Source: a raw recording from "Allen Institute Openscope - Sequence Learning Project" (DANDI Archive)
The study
Head-fixed mice on a running wheel passively watch three 2 s greyscale natural movie clips (A, B, C) while two-photon microscopy images visual cortex, before, during and after training on the fixed sequence A-B-C. It asks whether cortical neurons come to predict a learned sequence.

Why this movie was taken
One of many recordings, not chosen for what it shows; random-order session, no earlier training on record. Awake female mouse 688425, 142 days old, Cux2-CreERT2;Camk2a-tTA;Ai93, 49 min into the session. Posteromedial visual cortex (PM), 275 µm deep; GCaMP6f in upper-layer excitatory neurons brightens when a cell fires. Left: fluorescence. Right: same field, dF/F against each pixel's clip median, 0% black to +114% white; flickering speckle is noise. 1.21 µm per pixel; 142 frames, 0-59.32 s, about 0.42 s apart, each averaging 4 raw frames, so brief events blur. Motion-corrected, smoothed; bleaching uncorrected. Onsets (s), 2 s each: A 2.8, 4.8, 6.8, 36.8, 44.8, 50.8, 54.8, 56.8; B 0.8, 12.8, 14.8, 24.8, 26.8, 40.8, 46.8, 58.8; C 10.8, 16.8, 18.8, 20.8, 22.8, 30.8, 38.8, 52.8; grey -1.2, 8.8, 28.8, 32.8, 34.8, 42.8, 48.8. Running: about 28-44 cm/s until 27 s, 10-23 cm/s until 45 s, near 0 at 45-51 s, then up to 24 cm/s.

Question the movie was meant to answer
Which cells change in brightness, when, and is there any relation to clip identity, grey screen or running?

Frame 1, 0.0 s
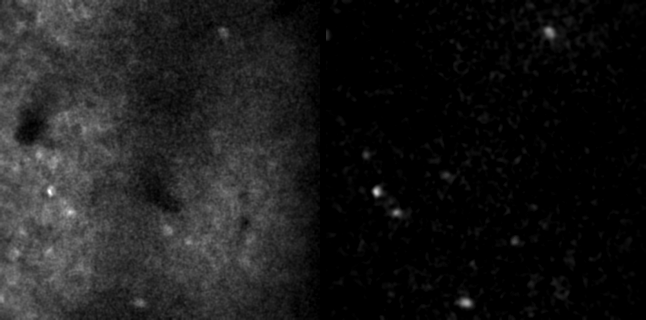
Upper-layer excitatory neurons of area PM, a higher visual area, sit here in a dense neuropil of their own dendrites and axons, which gives the diffuse GCaMP6f haze. The dark gaps are most likely blood vessels, which carry no indicator and shadow the tissue below. When a neuron spikes, calcium enters through voltage-gated channels and binds GCaMP6f, so its soma brightens within tens to hundreds of milliseconds and fades over several hundred more. In other recordings such neurons fire sparsely, driven by visual input and modulated by locomotion and arousal. Randomly ordered clips test whether particular cells favour A, B, C or the grey screen, before any sequence has been trained in.

At this moment the mouse is running fast and the screen has been grey for 1.2 s. Most of the population is near its baseline, but four compact spots stand well above their own medians: two neighbours near the large vessel, one at the far edge of the field beyond them, and one in the dim opposite corner. A few others are faintly raised. These cells have probably fired recently, either spontaneously, with running or in response to grey onset, or they retain calcium from the preceding stimulus; one frame cannot separate these.

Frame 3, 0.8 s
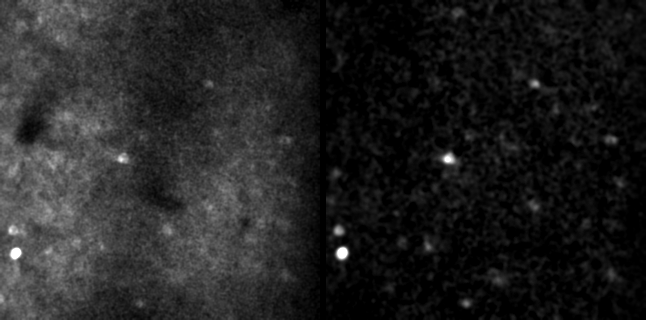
Activity has passed to a different set of neurons. The two neighbours near the large vessel decline through 0.4 s and are near baseline by 0.8 s. The cell in the dim corner has also faded, while the one at the far edge stays weakly raised. This fits spiking having stopped and calcium being pumped out as GCaMP6f unbinds it.

Meanwhile, a neuron at the field's edge beyond that pair jumps from baseline to the top of the dF/F scale by 0.4 s and remains there, probably after a burst of spikes. Its neighbour, a cell near the centre and a dimmer one across the field are faint at 0.4 s and clearly brighter at 0.8 s.

Clip B begins only at about 0.8 s, so these rises started during grey and B cannot have triggered them. B might have added to the latest increase, particularly in the central cell, but frame averaging prevents a firm call. Steady running cannot explain the turnover on its own, and most cells stay quiet.

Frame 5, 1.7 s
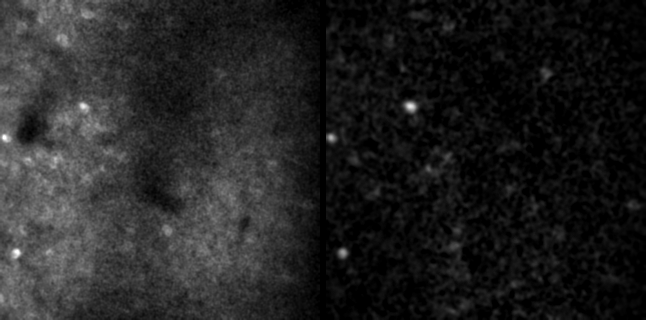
The neurons that became active during grey are falling quiet as clip B plays, and two others are taking over. The central cell drops sharply by 1.3 s and is near baseline by 1.7 s, so B did not sustain its firing, whatever it added at onset. The strongest cell, at the field's edge, declines more slowly through both frames, and its neighbour fades out. These staggered declines fit calcium clearance after bursts of different size or end time.

A neuron at the edge beside the large vessel appears at 1.3 s, within about 0.4 s of B's onset, and stays bright. Another, on the other side of that vessel, is near baseline at 1.3 s but bright at 1.7 s, roughly 0.9 s into the clip. The first could be responding to clip onset and the second to a later feature of B, but spontaneous firing would look the same. The next B, at 12.8 s, offers a test.

While few somata respond, the neuropil does: diffuse signal climbs from about 4% below its clip median at 0.0 s to 10% above it at 1.3 s, and is still 9% above at 1.7 s. Leaving grey for B probably drives many axons and dendrites that are too fine to resolve. In V1, neuropil responds to visual stimuli more reliably than neighbouring somata (PMC5519560). The rise was already under way at 0.4 s, so faster running or arousal may also contribute.

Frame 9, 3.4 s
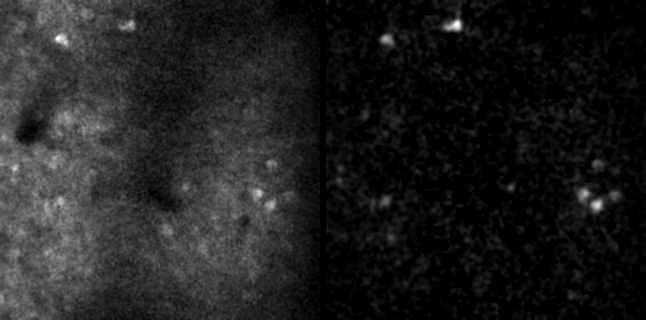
A new group of neurons has become active around the switch from B to A, while those active during early B have gone quiet. The neuron across the large vessel drops from bright to near baseline by 2.1 s, so its event was brief, and the edge neuron beside that vessel fades more gradually. Late in B, only a cell near the centre flares clearly, at 2.5 s. The neuropil, in contrast, stays about 9% above its median through the whole of B and falls to about half that by 3.4 s, once A is playing, so B's input was sustained even though few somata followed it.

At 2.9 s a neuron on the far side of the field reaches the top of the scale. Clip A had started only about 0.1 s earlier, so this is borderline for a visual response. By 3.4 s it has largely faded, but two close neighbours are bright and a third fainter, as are two sites at the opposite edge; one of these was weakly raised during B.

About 0.6 s into A, this timing fits a visual response, and the neighbours may share input. Coincident spontaneous firing remains possible; the A repeats at 4.8 and 6.8 s will test this. Most cells remain quiet.

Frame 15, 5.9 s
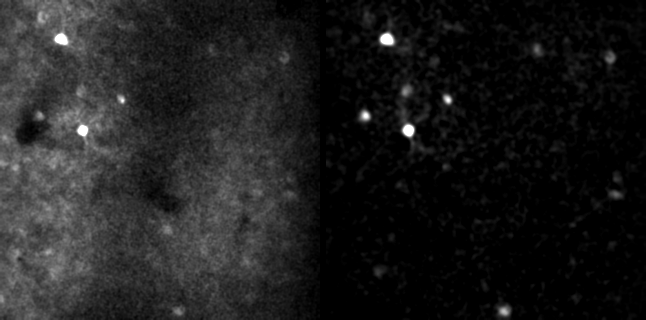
The second A repeats part of the first A's activity, so some of these neurons may be following the clip. The edge neuron near the large vessel peaks 1.0-1.4 s into the first A, dips at 4.6 s, rises again just after the second onset and is at the top of the scale by 5.5 s. A pair at that edge also brightens early in both, and a cell at the opposite edge appears about 1 s into each. This fits responses to particular movie features.

Other neurons do not repeat. The bright neighbours across the field are quiet by 4.2 s and barely return. A cell between the vessels jumps to the top of the scale only at 5.9 s, with a faint process, probably dendrite, below it. The cell beside the large vessel was already weakly raised before the second onset.

With two back-to-back trials, slow state changes or spontaneous bursts could mimic tuning; A repeats at 6.8 s.

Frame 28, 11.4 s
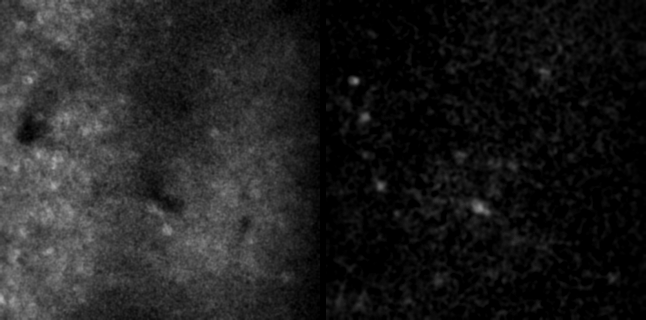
Most of the neurons active during the run of A clips fall quiet by grey, consistent with loss of visual drive, though some stop earlier. The strong edge neuron stays at the top of the scale through 8.4 s, fades by 9.7 s, 0.9 s into grey, and is nearly gone at 10.5 s; saturation hides any separate response to the third A. The cell between the vessels is already fading at 6.7 s, before that onset, arguing against its being reliably driven by A.

Two cells follow A better. One of the edge pair reaches the top of the scale at 7.2-8.0 s, after flaring early in the first A and more weakly in the second. The fainter of the far-side neighbours peaks 0.6-0.8 s into all three A clips, at about 33%, 45% and 81%, and is low in between. This favours a response to an early feature of A, although three back-to-back trials share one behavioural state. The opposite-edge cell that appeared about 1 s into the first two clips does not return.

Diffuse signal sinks from 7% above its median at 7.2 s to 10% below it at 10.5 s, so the neuropil loses drive as well. Two other cells are raised in mid-grey. Then at 11.4 s, 0.6 s into C, diffuse signal rises across the whole field, probably visually driven neuropil, with a brighter patch beside the central vessel. Running stays fast, so stopping cannot explain the quieting.

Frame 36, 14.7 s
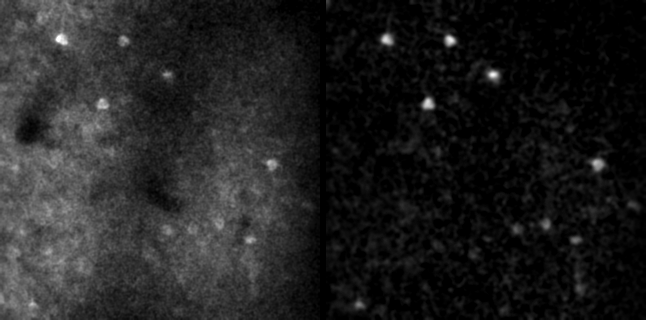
A scattered group of neurons becomes active together late in clip B, after C and early B recruited only a few cells. About 1.0 s into C, a corner neuron reaches the top of the dF/F scale, then fades, and the cell beside it becomes bright at 12.2 s, 1.4 s into C. The cell beside the small vessel is at the top by 12.6 s, 1.8 s into C and before B starts, so C or spontaneous firing began its event. Its neighbour, faint before B, peaks at 13.0 s and falls by 13.5 s.

By 14.3 s, 1.5 s into B, four cells beyond the large vessel are rising, and by 14.7 s all are bright. A cell across the field, weakly raised since late C, strengthens too. Shared drive from a late B feature is plausible, but the first B showed no comparable group at this phase, nor do its early responders near the large vessel clearly return. Trial-to-trial variability or a coordinated spontaneous event could explain this; B restarts at 14.8 s.

The diffuse rise from C has subsided by 13.0 s without a matching return at B onset. It returns only late in B, reaching about 6% above its median at 14.7 s with the somatic group, so input to the area rises along with these cells' firing.

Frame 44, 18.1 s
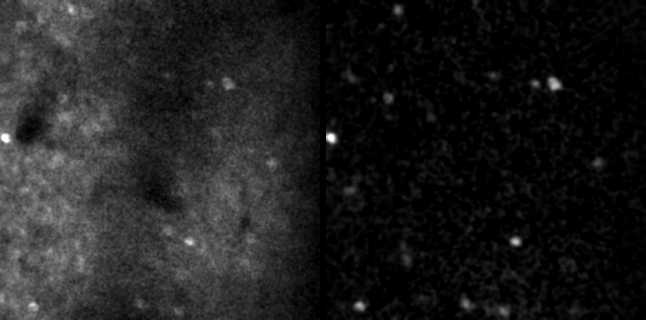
The second B brings back part of the previous late-B group, so a feature late in this clip may be driving those neurons. Beyond the large vessel, one of the four cells is nearly gone and two are fading by 15.1 s. The fourth stays bright, dips by 16.0 s, then strengthens at 16.4 s, 1.6 s into B, when a second cell also flares and another only faintly returns. A new pair near the edge below the large vessel joins at 16.4-16.8 s, and diffuse signal rises again to about 5% above its median. The first group rose at this same phase, which favours shared visual drive, but the clip at 0.8 s evoked no such group, so the response is unreliable or the match is chance.

The cell across the field peaks around B onset and declines without a matching late rise, so it does not follow this pattern.

After the switch to C, a different set is active: by 17.7 s a far-side cell, one below the central vessel and the corner cell that also fired late in the first C are bright. The edge neuron beside the large vessel jumps to the top of the scale at 18.1 s, 1.3 s into C. C repeats at 18.8 s.

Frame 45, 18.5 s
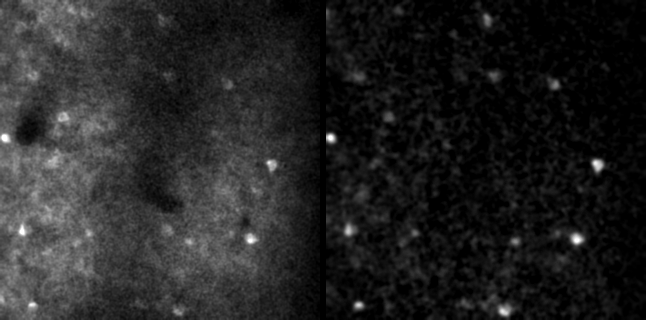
More neurons become active at once late in clip C, and the neuropil rises with them: diffuse signal jumps from 2% to nearly 10% above its median within one frame, and about a dozen cells are bright. The far-side cell and the one below the central vessel lose about a third of their dF/F, so their firing has probably slowed. The edge neuron beside the large vessel stays bright, which fits continued firing or slow decay after a larger burst. The corner cell is at its strongest in this clip, 1.7 s in, close to the phase at which it fired in the first C.

The cell beside the small vessel goes from near baseline to the top of the scale, and one near the opposite edge also appears. Two others, already weakly raised, strengthen sharply. These rises come before the 18.8 s repeat, so that onset cannot explain them. The small-vessel cell was also at the top of the scale at 12.6 s, 1.8 s into the first C, so its return at the same phase suggests a late-C feature. The wider group and the diffuse burst had no counterpart late in that clip, so a brief arousal or network event could have added to visual drive.

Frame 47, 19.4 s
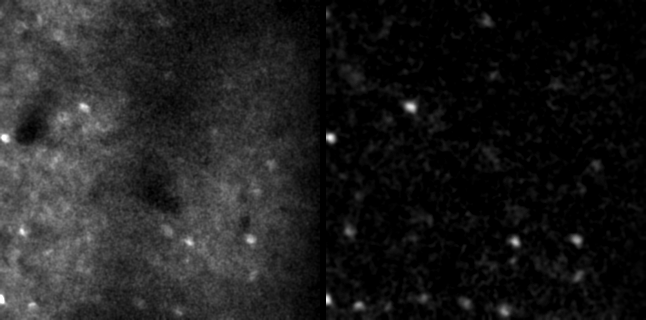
Firing passes to a new set of neurons as C restarts, and the late-C group breaks up at different rates. The cell near the edge below the large vessel reaches the top of the scale at 18.9 s, only 0.1 s after onset; it was already rising, so the restart did not start its event, and it has lost more than half its signal by 19.4 s. One far-side cell fades sharply, while the cell beside the small vessel stays bright before declining, which fits briefer versus longer spiking.

By 19.4 s, 0.6 s into C, a neuron beyond the large vessel goes from near baseline to near the top of the scale. A different corner cell, at the very edge, and one near the centre also brighten, with weaker rises elsewhere. This timing suits visual drive, but spontaneous bursts could coincide. The edge neuron beside the large vessel dips and recovers, probably by firing again.

The diffuse burst collapses to 4% above its median at 18.9 s and 2% at 19.4 s, so it was brief. No new diffuse rise follows this C onset, unlike the one seen 0.6 s into C at 11.4 s after grey, which weakens its reading as a reliable response to C.

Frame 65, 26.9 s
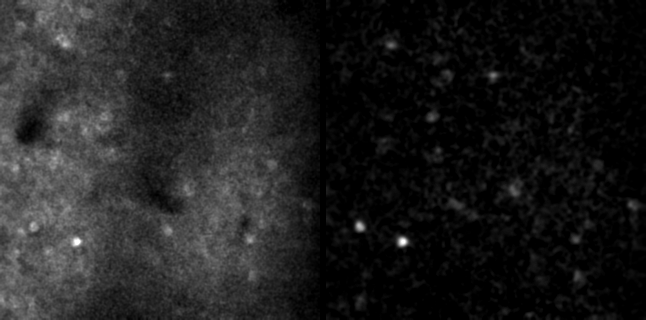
The run of C clips recruits the most neurons so far, 12-17 at once at 19.8-20.6 s, and brings several back at a similar phase, the strongest evidence so far for visual drive. The cell beside the small vessel, which fired late in C at 12.6 and 18.5 s, reaches the top of the scale again at 20.6, 22.7 and 24.4 s, 1.6-1.9 s into each clip, and fades through B. A neuron near the large vessel also peaks late in these three C clips and has faded by 25.7 s. The corner cell peaks about 1.5 s into two of them; in the C at 18.8 s it peaked earlier, near 0.6 s. Selectivity for late-C features now seems more likely than coordinated spontaneous firing for these cells.

Reliability varies: another cell beyond the large vessel is modest late in one C but tops the scale in another, and the edge neuron fades by 23.1 s without returning.

The edge-side pair that first fired late in B at 16.4-16.8 s is bright again at 26.5 s, 1.7 s into the next B, and stays so at 26.9 s, just after the repeat. Both also flared at 21.0-21.5 s in C, so they are not strictly B-selective. Running stays fast, so speed cannot easily explain the alternation.

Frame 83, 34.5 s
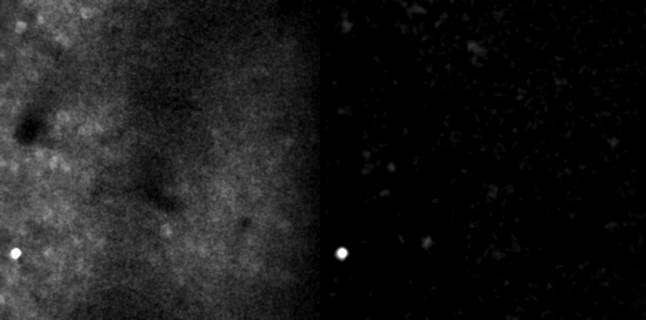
Activity follows the screen more clearly here: the population quiets in grey and recovers during C. Diffuse signal falls to about 10% below its median within 0.7 s of grey onset, is lowest at 29.9 s, 12% below, and is back to 4% above at 31.6 s, 0.8 s into C. It sinks again through the next grey. This fits loss and return of visually driven input to the neuropil. Running slowed near 27 s and stayed slower; in PM, activity during stimuli is often negatively correlated with running speed (PMC8967903), so slowing is not an obvious cause, and it cannot easily explain the rebound.

The cell beside the central vessel is bright 1.4 s into B, still bright 0.6 s into grey and near baseline by 30.7 s. It is bright again in C, persists 0.4 s into grey and is gone by 34.5 s, suggesting visual drive without strict clip selectivity. A neighbour joins it only in C. The corner cell that fired in earlier C clips is quiet through grey and peaks at 32.4 s, 1.6 s into this C.

Another corner neuron saturates with a visible process, probably dendrite, then decays after a large burst. An edge neuron, absent at 33.2 s, tops the scale from 34.1 s, 1.3 s into grey. It is the cell that saturated in grey at 0.4 s, so its firing may be spontaneous or a delayed offset response.

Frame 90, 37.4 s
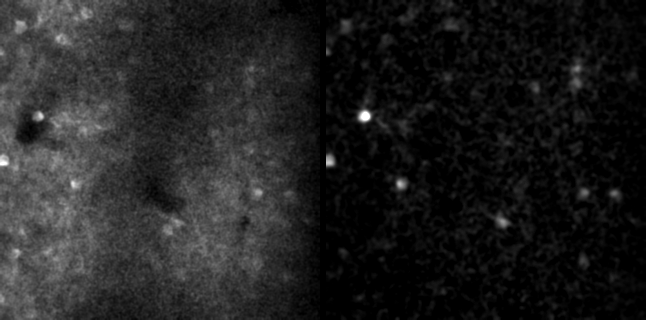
The population stays sparse through the last 2 s of grey, then more neurons become active at once as clip A begins. The edge neuron that fired in grey drops by 34.9 s but fades slowly until it is nearly gone at 37.4 s, longer than GCaMP6f usually takes to decay, so it probably kept spiking weakly. A few other cells rise modestly in grey, showing that firing without a clip continues.

At 37.0 s, 0.2 s into A, diffuse signal rises across the field, and a cell beside the large vessel, one at the edge below it and one between the two vessels brighten together. By 37.4 s the first tops the scale, and cells near the central vessel and on the far side join. None was clearly active at 36.6 s, so this fits visual drive to somata and neuropil. A change in arousal or running could contribute. Whether these cells prefer A or respond to any clip after grey is unresolved; A at 44.8 s, also after grey, can test repeatability.

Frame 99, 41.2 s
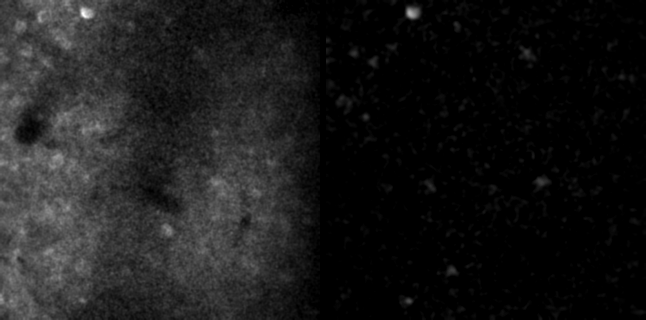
The cells recruited at A onset fall quiet at different rates, and much of the diffuse rise subsides while A is still playing. This favours a transient response to the change from grey over sustained drive from A. The edge cell and the one between the vessels are nearly gone by 38.7 s. The cell by the central vessel peaks at 37.9 s with a faint process, probably dendrite, then drops. The cell beside the large vessel fades slowly through C, probably after a larger burst.

A different edge neuron reaches the top of the scale by 38.7 s, just before C begins at 38.8 s, so C did not start its event. It stays there through 40.4 s, so it probably kept spiking, and is fading by 41.2 s, 0.4 s into B.

C itself recruits only a few cells, but one is telling: the corner cell goes from baseline to about 64% at 40.4 s, 1.6 s into C, the phase at which it fired in earlier C clips. It does so at much slower running, so a late-C feature is now its likeliest drive. The cell beside the small vessel, which fired late in five earlier C clips, stays silent here, as it did in the C at 30.8 s, so its response is not reliable. Slower running or a change in arousal could have reduced it.

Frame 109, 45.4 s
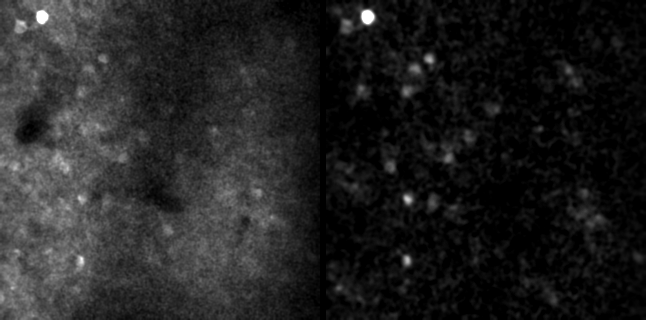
Leaving grey again wakes many neurons together, supporting a visual response to the transition. Late in B, a cell on the near side of the central vessel fires strongly enough to show branching processes, probably dendrites, at 42.1 s; they fade by 42.5 s while its soma stays bright. In grey the population quiets, but a cell below the large vessel is bright at 43.3 s, and an adjacent one appears to take over by 44.2 s and stay active, so firing without a clip continues.

By 45.4 s, 0.6 s into A, about a dozen scattered somata are active and diffuse signal has risen from 5% below its median to 7% above, as at 37.0 s. The mouse stops near 45 s. In PM, activity during stimuli is often negatively correlated with running speed (PMC8967903), so stopping or an arousal shift could contribute, although the rise follows clip onset within 0.6 s. An edge neuron bright late in B now saturates, so it is not strictly A-selective. The active cells do not clearly match the earlier A group, so clip preference stays unresolved.

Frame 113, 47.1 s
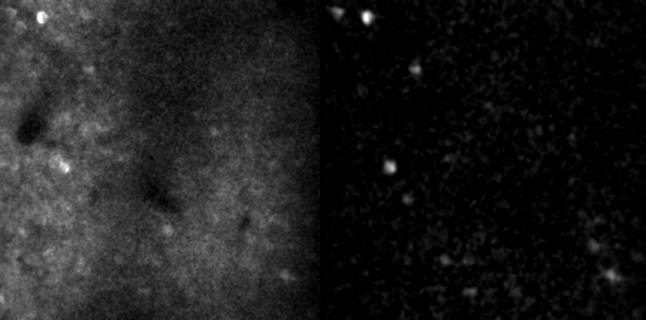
The population response to leaving grey is again transient: diffuse signal falls sharply by 45.9 s, 1.1 s into A, and most recruited somata fade by 46.7 s while A is still playing. This repeats the course of the earlier grey-to-A change and fits adaptation to a new image. The mouse has now stopped running, but the quieting followed the same course at 37-38 s while it ran, so a change in speed is not needed to explain it.

Some neurons outlast the group. The cell below the large vessel strengthens from 45.4 to 46.7 s and stays bright, so it probably kept spiking, perhaps driven by later features of A. A cell beyond that vessel peaks at 45.9 s and fades slowly, while its neighbour dims and then recovers at 46.3 s, probably by firing again. The saturated edge neuron declines only slightly.

A corner neuron and one in the opposite corner are already bright at 46.7 s, just before B, so B did not start their events. At 47.1 s, 0.3 s into B, no population rise appears, unlike the response after grey.

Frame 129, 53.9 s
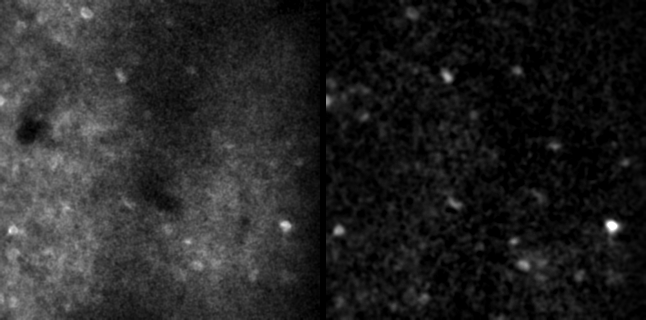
Leaving grey for A again recruits neurons together, mostly around the large vessel, even though the mouse has only just begun to run again. By 51.7 s, 0.9 s into A, the cell beside that vessel and one beyond it top the scale, and the pair below strengthens. One cell of that pair stayed bright through B and grey, and its partner joined before A, so the onset did not start their events. A nearby cell is bright late in B, faint in grey and bright again in A. A far-side one is modest late in B, flares in mid-grey and tops the scale in A, so neither is strictly clip-selective. Most fade by 52.6 s, while A still plays.

The diffuse step at A is smaller than at earlier grey exits, because the neuropil had already recovered from 6% below its median to slightly above it by 49.6 s, within grey. The mouse was still near rest, so arousal or internal activity can raise the neuropil without a clip.

The cell below the small vessel saturates late in B, remains bright 1.7 s into grey and is gone in A, so it probably kept firing without a clip.

At 53.9 s, 1.1 s into C, diffuse signal peaks about 12% above its median, the highest so far, and a far-edge cell saturates. No grey preceded C, so renewed running or arousal could contribute alongside visual drive.

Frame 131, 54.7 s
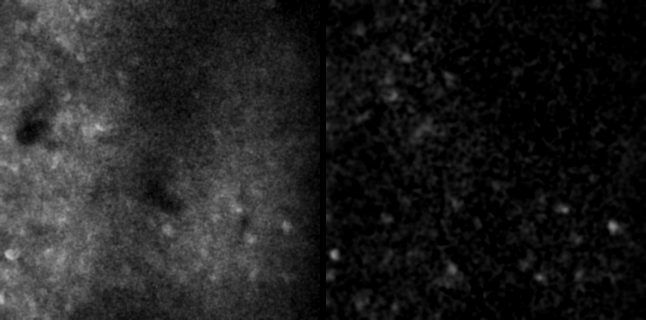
Neuropil drive and most of the mid-C group subside before C ends, while a few other neurons fire late in the clip. The diffuse rise is much weaker by 54.3 s and the far-edge cell declines through both frames, consistent with a transient response and calcium clearance.

The corner cell, low at 53.9 s, reaches about 55% at 54.3 s, 1.5 s into C. It has now fired at or near this phase in seven of eight C clips, at fast and slow running, which makes a late-C feature its likely drive. The cell beside the small vessel does not join it: it is at baseline at 54.3 s and only faintly raised, near 20%, at 54.7 s. A far-side cell across that vessel brightens modestly at 54.3 s and stays raised at 54.7 s. Its rise precedes A at 54.8 s, so A cannot have caused it.

Near the opposite edge, one cell fades as its neighbour becomes and stays bright. The cell beside the central vessel strengthens at 54.3 s then drops, as does an edge cell near the large vessel, suggesting brief firing. Such staggered timing could reflect different movie features or spontaneous spiking.

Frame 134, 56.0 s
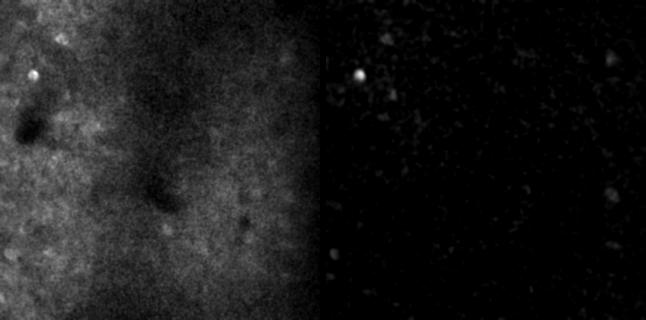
The population quiets as A directly follows C, with one strong exception. Most cells active late in C lose signal within 0.3 s of A onset, including the far-side cell across the small vessel, which fits brief spiking followed by calcium clearance. The cell at the near edge below the large vessel fades more slowly and is still faintly raised at 56.0 s. Two neighbours beyond that vessel are modestly bright at 55.1 s, then weaken.

Diffuse signal also falls, to about 7% below its median by 56.0 s. That is as low as in most grey periods although a clip is playing and the mouse is running again, so a quiet neuropil does not require a blank screen. The three A clips that followed grey each recruited many cells; this one does not, which favours a response to leaving grey over a response to A itself. Different arousal could contribute.

Between 55.5 and 56.0 s, about 1 s into A, another neuron beyond the large vessel goes from near baseline to near the top of the scale, probably after a burst of spikes. A feature of A could drive it, but so could spontaneous firing; its behaviour near 58.0 s, in the A repeat, offers a test.

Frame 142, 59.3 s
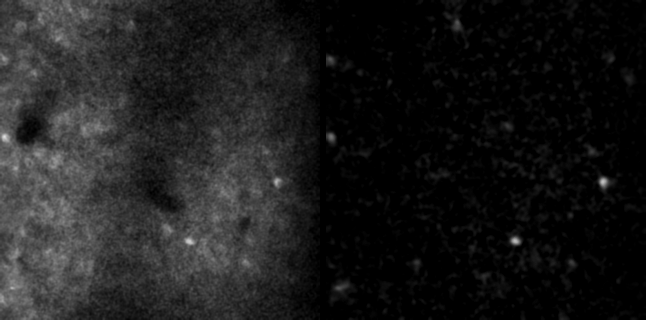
Firing passes through several small groups as A repeats and B begins, with no strong population response at either switch. The cell beyond the large vessel stays near the top of the scale at 56.4 s but is faint by 57.2 s. Near the same phase of the repeat, at 58.1 s, it is only modestly raised, so this test gives little support for reliable drive by A.

After A restarts, diffuse signal recovers slightly and an edge neuron fires strongly, topping the scale by 57.2-57.6 s before fading by 58.9 s. It is the one of the edge pair that fired early in all three A clips at 2.8-8.8 s. It was nearly silent in the four A clips between and has not fired clearly outside A, so it looks A-preferring but unreliable. A far-edge cell flares at 58.1 s, stays bright at 58.5 s, then decays, which fits a brief burst.

At 58.9 s, two cells near the central and small vessels are bright and a third is weaker. B is only 0.1 s old, so their firing probably began late in A. By 59.3 s, the edge cell beside the large vessel appears 0.5 s into B, resembling its timing in the first B, but its earlier absence in B and its firing in C argue against reliable B selectivity.

